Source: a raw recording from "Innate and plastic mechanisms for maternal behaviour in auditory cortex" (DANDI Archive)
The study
Virgin female mice can learn to retrieve pups that call from outside the nest while co-housed with a mother and litter. The authors imaged calcium in excitatory or inhibitory neurons of female auditory cortex during pure tones, recorded pup calls and calls morphed faster or slower, to ask how much of the sensitivity to pup calls is innate and how experience and oxytocin shape it.

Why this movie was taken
It is one of many recordings made to measure sound responses of single neurons in naive and experienced females. It shows in vivo two-photon imaging of the left auditory cortex of mouse EV104 (C57BL/6), a pup-experienced, co-housed virgin. One grey panel shows a calcium indicator (type not recorded) in inhibitory neurons; a cell brightens as calcium rises with firing. Pure tones in half-octave steps were played, but their times are not stored. The clip is raw frames 103-336 of 1450, about 0.26 s apart, 0 to 58.11 s. It is a 7-frame (1.8 s) running mean with spatial smoothing, which blurs fast events; fine flickering grain is photon noise. Contrast is fixed; motion and bleaching are uncorrected. Scale is unknown; the picture may be rotated or mirrored. The excerpt was not chosen for its content and may be uneventful.

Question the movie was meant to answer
Do inhibitory neurons change in brightness during a period when tones are played, and if so which ones, when and for how long?

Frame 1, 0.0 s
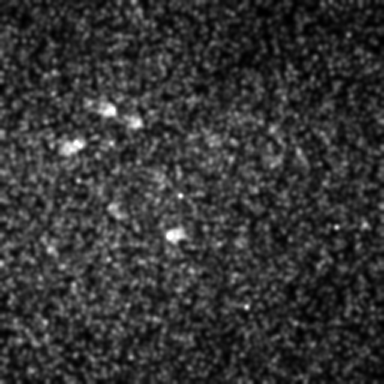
The inhibitory (GABA-releasing) neurons of auditory cortex are a sparse minority among excitatory cells, which go unlabelled here. Tone-driven input reaches them from the thalamus and neighbouring excitatory neurons; when they spike, calcium enters through voltage-gated channels and the indicator brightens. In other work, activating parvalbumin interneurons lowers baseline firing in excitatory cells more than firing during tones, so tone responses stand out better (PMC4668086), and pup experience alters inhibition in this cortex (PMC9946766). Half-octave tones probe which of these cells respond, and to which frequencies, in a virgin that has lived with a mother and litter.

At the outset only a few cells stand clear of the background: two neighbouring bright bodies, a third elongated one close by that may be two touching cells or a soma with a proximal dendrite, and an isolated bright one farther off. A dimmer cell lies between that isolated cell and the cluster, and faint patches elsewhere are probably weakly labelled or out-of-focus somata and neuropil. Most labelled cells are therefore probably near resting calcium and lost in photon noise. The bright ones could be firing, but high indicator expression or calcium buffering would look the same in one frame; only a rise and decay will separate these.

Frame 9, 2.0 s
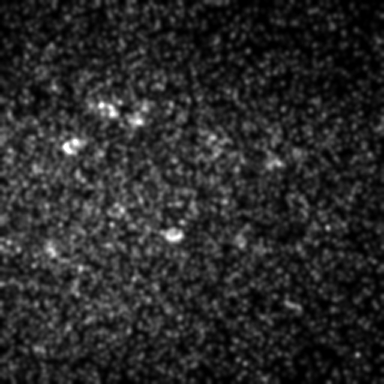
The network opens on a falling signal: the diffuse fluorescence between the somata starts about a third above its usual level and settles by about 2 s. This glow comes from fine processes and out-of-focus cells, so many labelled neurons may have been active together just before the clip and are now clearing calcium. The onset lies outside the clip, so its cause cannot be told.

Among the somata, the clearest change is in the weak cell near the edge of the field, beyond the elongated one. It gains signal within the first second and still holds it at 2.0 s, as a soma with raised calcium would, though the gain is only a few times the photon noise. The two neighbouring cells, the elongated one and the isolated one all stay bright without a convincing rise or decay. This favours high resting indicator signal in them, although steady firing would also hold calcium up. The crescents in the elongated and isolated cells are no larger a change than photon noise makes on a steady soma, so they report neither firing nor a shift of focus.

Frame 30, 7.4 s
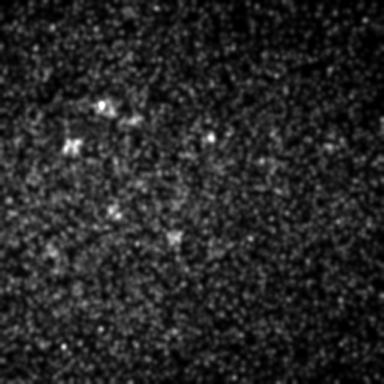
The isolated inhibitory neuron may be coming down from a period of raised calcium: it stays bright to about 4.6 s, then fades over roughly three seconds to a dim patch. Calcium clearance after firing slows or stops could produce such a decline, so high resting signal, which I favoured earlier, now explains this cell less well. No onset was seen, however, and the fall is only just larger than photon noise would give.

The weak soma beyond the elongated cell keeps its raised signal to about 6 s and then weakens, so its calcium was probably up for several seconds. The rounder of the two neighbouring cells loses about half its signal after 4.6 s, while its longer partner and the elongated cell hold theirs. The dim cell gains a little from 5.6 s to a peak near 6.7 s, within noise. Cells this close following different courses, without moving sideways, argues against a common tissue shift. The diffuse signal between the somata rises by a few per cent around 4.4 s and then falls to its lowest level; a faint network response is possible, but too small to interpret alone.

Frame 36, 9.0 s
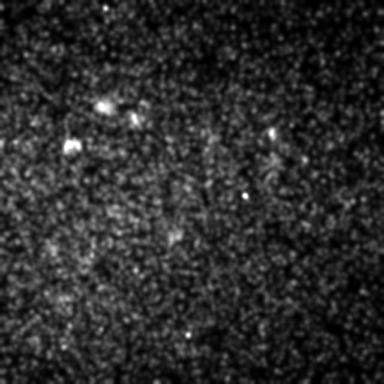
The inhibitory network may be entering a joint calcium rise. From about 8.2 s the diffuse signal between the somata, which comes from fine processes and out-of-focus cells, climbs to more than a tenth above its usual level by 9.0 s, after several quiet seconds. The change is spread over the whole labelled region rather than confined to one soma. Shared thalamic or local excitatory input could recruit many inhibitory processes at once, as a tone would.

Among the somata, the rounder of the two neighbouring cells brightens with it, mainly toward 9.0 s. The elongated cell and the longer neighbour also look fuller, but by no more than photon noise allows. The dim cell that peaked near 6.7 s fades to a diffuse patch, so the somata do not all follow the diffuse rise. Isolated points that appear abruptly elsewhere are probably photon noise stretched by averaging, not cells firing. The rise could be tone-driven, but no tone time is known.

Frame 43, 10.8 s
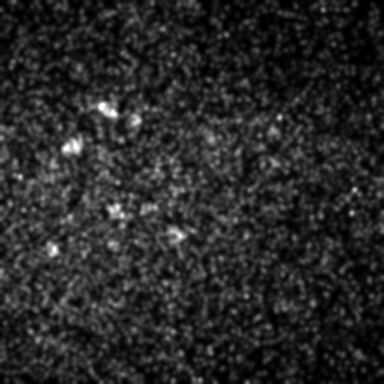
The inhibitory network completes a brief, widespread calcium rise. The diffuse signal from processes and out-of-focus cells peaks about 15% above its usual level near 9.5 s and is back by about 10.5 s. It lasts hardly longer than the 1.8 s average, so the underlying response was probably shorter. It comes about five seconds after the faint rise near 4.4 s, a spacing that hints at a paced stimulus. A change in laser power or detector gain would have scaled the bright somata too, and most of them change little.

The rounder of the two neighbouring cells joins in: its signal roughly doubles from its low near 7 s, stays high to about 10 s and weakens by 10.8 s. The weak soma beyond the elongated cell also brightens, from about 9.0 s to a maximum near 10.5 s. Its peak follows the diffuse one, which fits spiking that outlasts the shared input, though its rise is modest. The isolated neuron and the dim cell gain slightly. The elongated cell keeps its signal while its outline flickers with photon noise. A tone is the likeliest cause of the shared rise, but no tone time is stored to confirm it.

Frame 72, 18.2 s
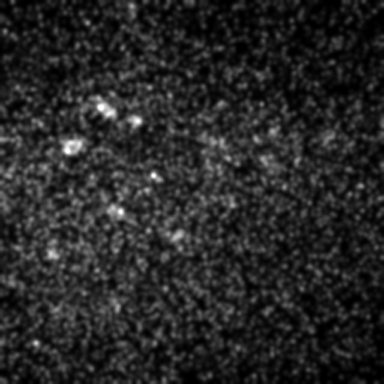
The weak soma beyond the elongated cell completes a rise and fall: still raised at 10.8 to 11.3 s, it is back near its earlier low by about 12 s. Spiking that stopped, followed by calcium clearance, would explain this, and no neighbouring soma traces the same course. A slight gain at 16.9 to 18.2 s is within photon noise.

The diffuse signal from inhibitory processes and out-of-focus cells rises again, by about 6%, near 14.1 s. This is about five seconds after the larger rise at 9.5 s, as that one followed the faint rise at 4.4 s. Regular spacing with unequal size is what a series of tones at different frequencies would give, if the local processes prefer some frequencies. The rounder neighbour, which joined the rise at 9.5 s, shows no clear response this time.

The isolated neuron stays bright through 14.3 s and is weaker from 15.6 s, a gradual loss without a sharp onset that only just exceeds noise. The elongated cell stays bright throughout, and neither its dark centre nor the brief dimming of other cells exceeds photon noise, so neither reveals a change of focus.

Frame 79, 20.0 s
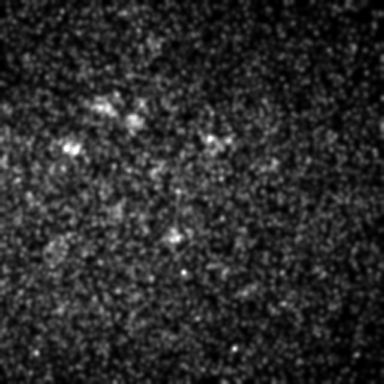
The diffuse inhibitory signal rises again, from about 18.4 s to roughly 8% above its usual level at 19.2 to 20.0 s. It arrives five seconds after the rise near 14.1 s, so the roughly five-second rhythm continues. Processes of many inhibitory cells taking up calcium together after each tone would produce this. The rounder of the two neighbouring cells also gains gradually and is brightest near 20.0 s, as it was during the rise at 9.5 s, which makes it the best candidate for a soma driven by the same input.

The isolated neuron gains some contrast from about 18.9 s, and the weakly labelled patch across the pair from the elongated cell strengthens over the same time. Both changes are small enough for photon noise. The dim cell weakens, which also lies within noise. The faint ring at the weak soma beyond the elongated cell, and the two lobes of the elongated cell, are likewise the grain expected on weakly lit somata, so they do not show cells moving through focus. The elongated cell keeps its high signal and does not visibly respond.

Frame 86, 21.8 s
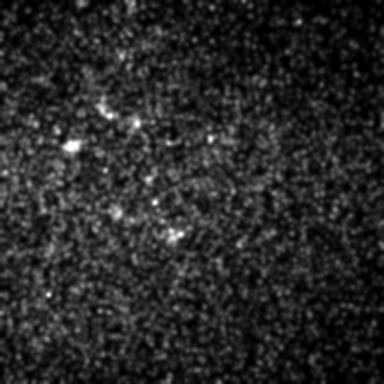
The inhibitory network falls back after its shared rise: the diffuse signal is at its usual level by about 20.5 s and stays there. The rounder of the two neighbouring cells remains fairly bright to about 21 s and then slips slightly. A soma that spiked more than its surroundings could clear its calcium a little later than the fine processes, but the running mean and photon noise prevent a firm comparison.

No other soma makes a convincing change. The elongated and isolated neurons stay bright, the dim cell stays weak, and the weak soma beyond the elongated cell remains near its low level. The crescents, lobes and compact spots that come and go in these cells are as expected from few photons on steady somata; the cells keep their positions, so no shift of the tissue is needed. A faint curved line between the isolated neuron and the cluster by 21.8 s is no stronger than this grain. Steady somata beside a brief diffuse signal would fit input that reaches many inhibitory processes without making most of these cells fire strongly.

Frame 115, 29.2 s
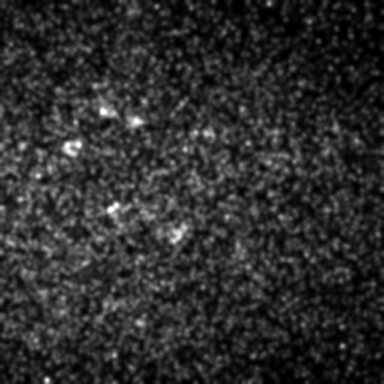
The inhibitory network is quiet for most of this interval and then rises sharply at its end. The diffuse signal from processes and out-of-focus cells stays flat from 21.8 to about 28.2 s, with nothing near 24.5 s, where the five-second rhythm would place a response. It then climbs to about 16% above its usual level by 29.2 s. If tones come every five seconds, a tone the local cells do not prefer would leave such a gap, followed by a strong response to one they do prefer.

The weak soma beyond the elongated cell sinks to its lowest level of the clip so far, around 25 to 27 s. It is therefore not simply a bright cell hidden by noise; its calcium has probably fallen well below its level in the opening seconds. The elongated neuron dims to a low near 26.5 s and recovers by about 28 s, and the isolated neuron gains slowly to 28-29 s, but photon noise alone could produce swings of this size. The open ring and crescents in these cells carry no more information than that. The curved line between the isolated neuron and the cluster has not persisted.

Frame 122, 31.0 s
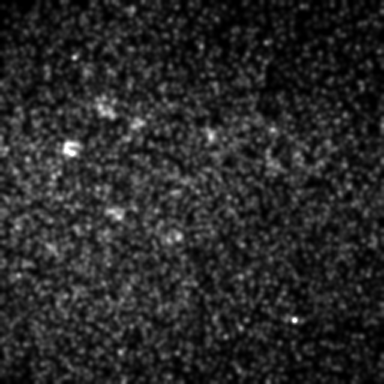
The inhibitory network gives one of its strongest brief rises: the diffuse signal peaks nearly a fifth above its usual level at about 29.7 s and is back by 30.7 s. This is ten seconds, two steps of the five-second rhythm, after the rise near 19.2 s. The short duration, close to the averaging window, suggests synchronous calcium entry into many fine processes rather than a slow change of state, probably in reply to a tone.

Most visible somata do not share it. The elongated neuron is only slightly brighter by 30.7 s, a gain within photon noise, and its bright C with a dark notch is no evidence of renewed spiking. The rounder neighbour, which joined earlier rises, loses signal here. The isolated neuron weakens, the dim cell keeps a modest signal, and the patch across the pair changes little. Bright somata standing still through a widespread rise argue against a change in illumination, and suggest that the input reaches processes more widely than it drives these cell bodies. Different cells may also prefer different tones.

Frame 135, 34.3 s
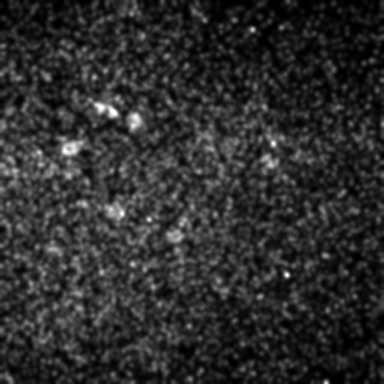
The inhibitory network begins another widespread rise, now with the rounder of the two neighbouring neurons. The diffuse signal is flat until about 33.3 s, then climbs to some 15% above its usual level by 34.3 s, five seconds after the strong rise near 29.7 s. The rounder neighbour climbs with it, from about 27 to 46 on a scale where it usually sits near 31, and is brightest at 34.3 s. Common thalamic or local excitatory drive would raise soma and surrounding processes together, and a tone is the probable source; a decay in the next seconds would support a short burst.

Its longer partner also looks brighter, but by no more than photon noise can give, so a rise in both cells is less certain than one in the rounder cell. The elongated and dim cells stay within their usual range and the isolated neuron weakens toward the end. The ring in the elongated cell and the band in the partner are noise-sized changes of outline, not evidence that the optical section has moved. The weak soma beyond the elongated cell gains only slightly.

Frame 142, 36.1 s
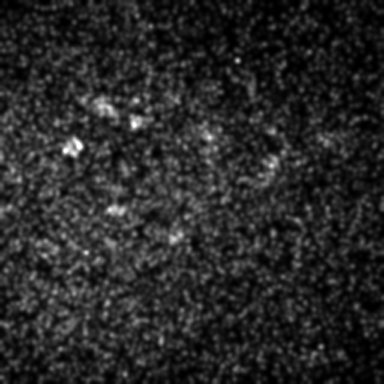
The widespread inhibitory rise ends here, and the rounder neighbouring neuron passes the test set for it. The diffuse signal holds a peak about 17% above its usual level near 35 s and falls back by 36.1 s; the rounder cell stays high to about 35.3 s and has lost part of its gain by 36.1 s. A short burst of spikes, followed by calcium clearance, would explain the soma, and shared input to many processes would explain the diffuse part. The averaging hides their true speeds.

The longer neighbour also weakens by 36.1 s, but its change never left the range of photon noise, so joint activation of the pair remains unproven. The isolated neuron is at its weakest near 35 s and recovers slightly, and the weak soma beyond the elongated cell dips before starting to recover: neither joins the shared rise. The elongated neuron's thick, lobed ring reflects few photons on a steady soma rather than renewed spiking. Most somata are therefore untouched by input that visibly reaches the surrounding processes.

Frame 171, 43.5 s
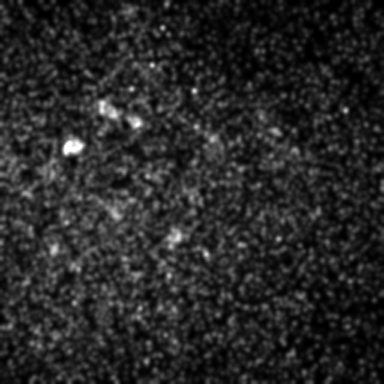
The inhibitory network shows one weak shared rise in this interval, and otherwise rests. The diffuse signal gains about 6% near 39.4 to 39.9 s, five seconds after the strong response near 35 s, and stays flat for the rest. If tones pace this rhythm, this tone drove the local processes much less than the last, as frequency preference would predict. The rounder neighbour rises at 40.4 to 41.0 s, slightly after the diffuse peak, but by no more than noise allows.

The weak soma beyond the elongated cell rises slowly to a small peak near 37 to 38 s and falls by 39 s, with no matching diffuse response, so this change, if real, is its own. The elongated inhibitory neuron reaches its brightest point at 43.5 s. Calcium building up from renewed spiking could do this, yet a steady cell of this brightness would reach such a peak by photon noise about as often as not, so no firing can be read from it. Its brief splitting into lobes and filling-in are of the same kind. The dim cell weakens near 38.7 s and again toward the end, and the isolated neuron strengthens slightly near 42 s, both within noise.

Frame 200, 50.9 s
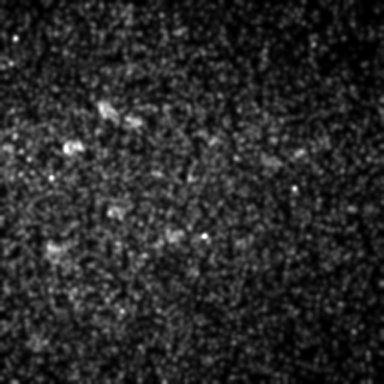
The weak soma beyond the elongated cell starts what becomes a clear calcium rise at the end of this interval. It is almost lost in the background around 48 s, climbs steadily from about 49 s, and by 50.9 s is about four times as far above its surroundings. Such a sustained climb is far slower than the averaging window, so calcium is probably building up through repeated spiking rather than one brief burst. Its neighbours do not climb with it, which makes tissue movement an unlikely cause.

The diffuse signal shows no rise near 45 s, where the five-second rhythm would place one, and only a weak one, about 6%, near 49.7 s. The soma begins to brighten around the time of that weak rise, but keeps climbing after it has ended, so it cannot simply be following the shared input.

The dim cell looks compact and bright between 48.4 and 49.7 s and is weaker by 50.9 s. A short burst of spikes is possible, yet photon noise gives peaks of this size in a steady cell. The elongated and neighbouring neurons hold their signals within noise, and the ring outlines carry no further information.

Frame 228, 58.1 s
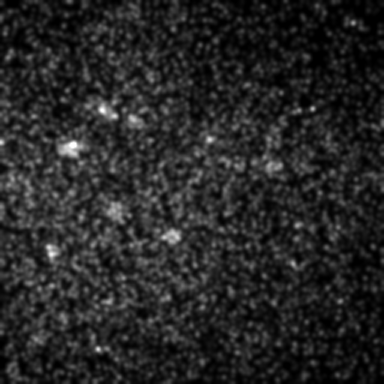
The weak soma beyond the elongated neuron, which lies across the dim cell from the isolated one, gives the clearest calcium event of the clip. It keeps brightening to a compact, intense body by about 51.5 s, stays high with a small dip near 53 s until about 55 s, and falls within about a second to a weak spot near 56.3 s. A partial return follows by 58.1 s. At its height it stands more than three times as far above its surroundings as between 20 and 30 s. Sustained or repeated spiking, then calcium clearance, would explain this. The elongated cell and the other neurons keep their places and do not follow, so a focus shift is unlikely.

The diffuse signal from inhibitory processes rises briefly, by about 9%, at 54.3 to 56.1 s, again on the five-second rhythm. It comes after the soma had already been bright for several seconds, so this soma's event is not simply a reply to that shared input. The isolated neuron's fluctuations and the dim cell's ring stay within photon noise. Over the clip, one soma varies strongly on its own, while brief widespread rises recur at about five-second steps, probably set by tones.

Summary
Auditory cortical inhibitory neurons receive thalamic and local excitatory input. Their spikes admit calcium, and their GABA release restrains neighbouring cells. Here, a few somata stayed visible for 58 s: an elongated neuron, two neighbours, an isolated neuron, a dimmer cell and a weak soma beyond the elongated one. Their positions barely changed, and their flickering outlines were no more than photon noise makes on steady cells.

Two kinds of change exceed that noise. The diffuse signal between the somata, from fine processes and out-of-focus cells, rose briefly and repeatedly: it started high and peaked near 4.4, 9.5, 14.1, 19.2, 29.7, 35.1, 39.4, 49.7 and 55.3 s. The peaks fit steps of about 5.1 s, with gaps near 24.7 and 45 s. The largest, at 9.5, 29.7 and 35.1 s, reached 15-20% above the usual level. Separately, the weak soma was raised for the first 6 s and near 9-11 s, was lowest near 25-27 s, and was brightest from 51 to 55 s. The steadily bright cells probably have high resting signal.

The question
The movie answers this largely, though indirectly. Inhibitory processes brighten together for under about two seconds, close to the averaging window, at regular five-second steps. Such spacing and unequal size fit tones of different frequency, but without tone times this remains an inference. Among somata, the rounder of the two neighbours follows the diffuse signal best, most clearly at 9.5 and 35.1 s. The weak soma shows the strongest single event, rising from about 49 s, high from 51.5 to 55 s and down by 56.3 s; it does not follow the five-second rhythm. The isolated neuron's fade between 4.6 and 7.4 s is marginal. The elongated neuron, the longer neighbour and the dim cell show no change beyond photon noise, so small responses in them cannot be excluded.

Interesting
1. The diffuse rises recur every five seconds while most bright somata hardly change. In another interneuron system, striatal cholinergic cells, the diffuse signal reflects spiking summed over many axons and dendrites (PMC6338468). The same may hold here. I am confident of the rhythm and that it is not a uniform gain change, and moderately confident that tones set it; sound-evoked movement or a stimulus-linked artefact could mimic it. Logged tone times and a silent control would decide.

2. The weak soma's slow event from 49 to 56 s begins near one small diffuse rise, but outlasts it and is high before the next. It could reflect spontaneous or state-dependent firing. I am fairly confident it is a real brightness change, since neighbours did not follow. Running or pupil recordings and motion-corrected traces from all 1450 frames would test its cause.

3. The rounder neighbour joins some diffuse rises, at 9.5 and 35.1 s, but not those at 14.1 or 29.7 s. It might prefer certain tones, or receive contamination from surrounding processes. Confidence is low to moderate. Repeated tones with known frequency, and correction for the surrounding signal, would separate these.

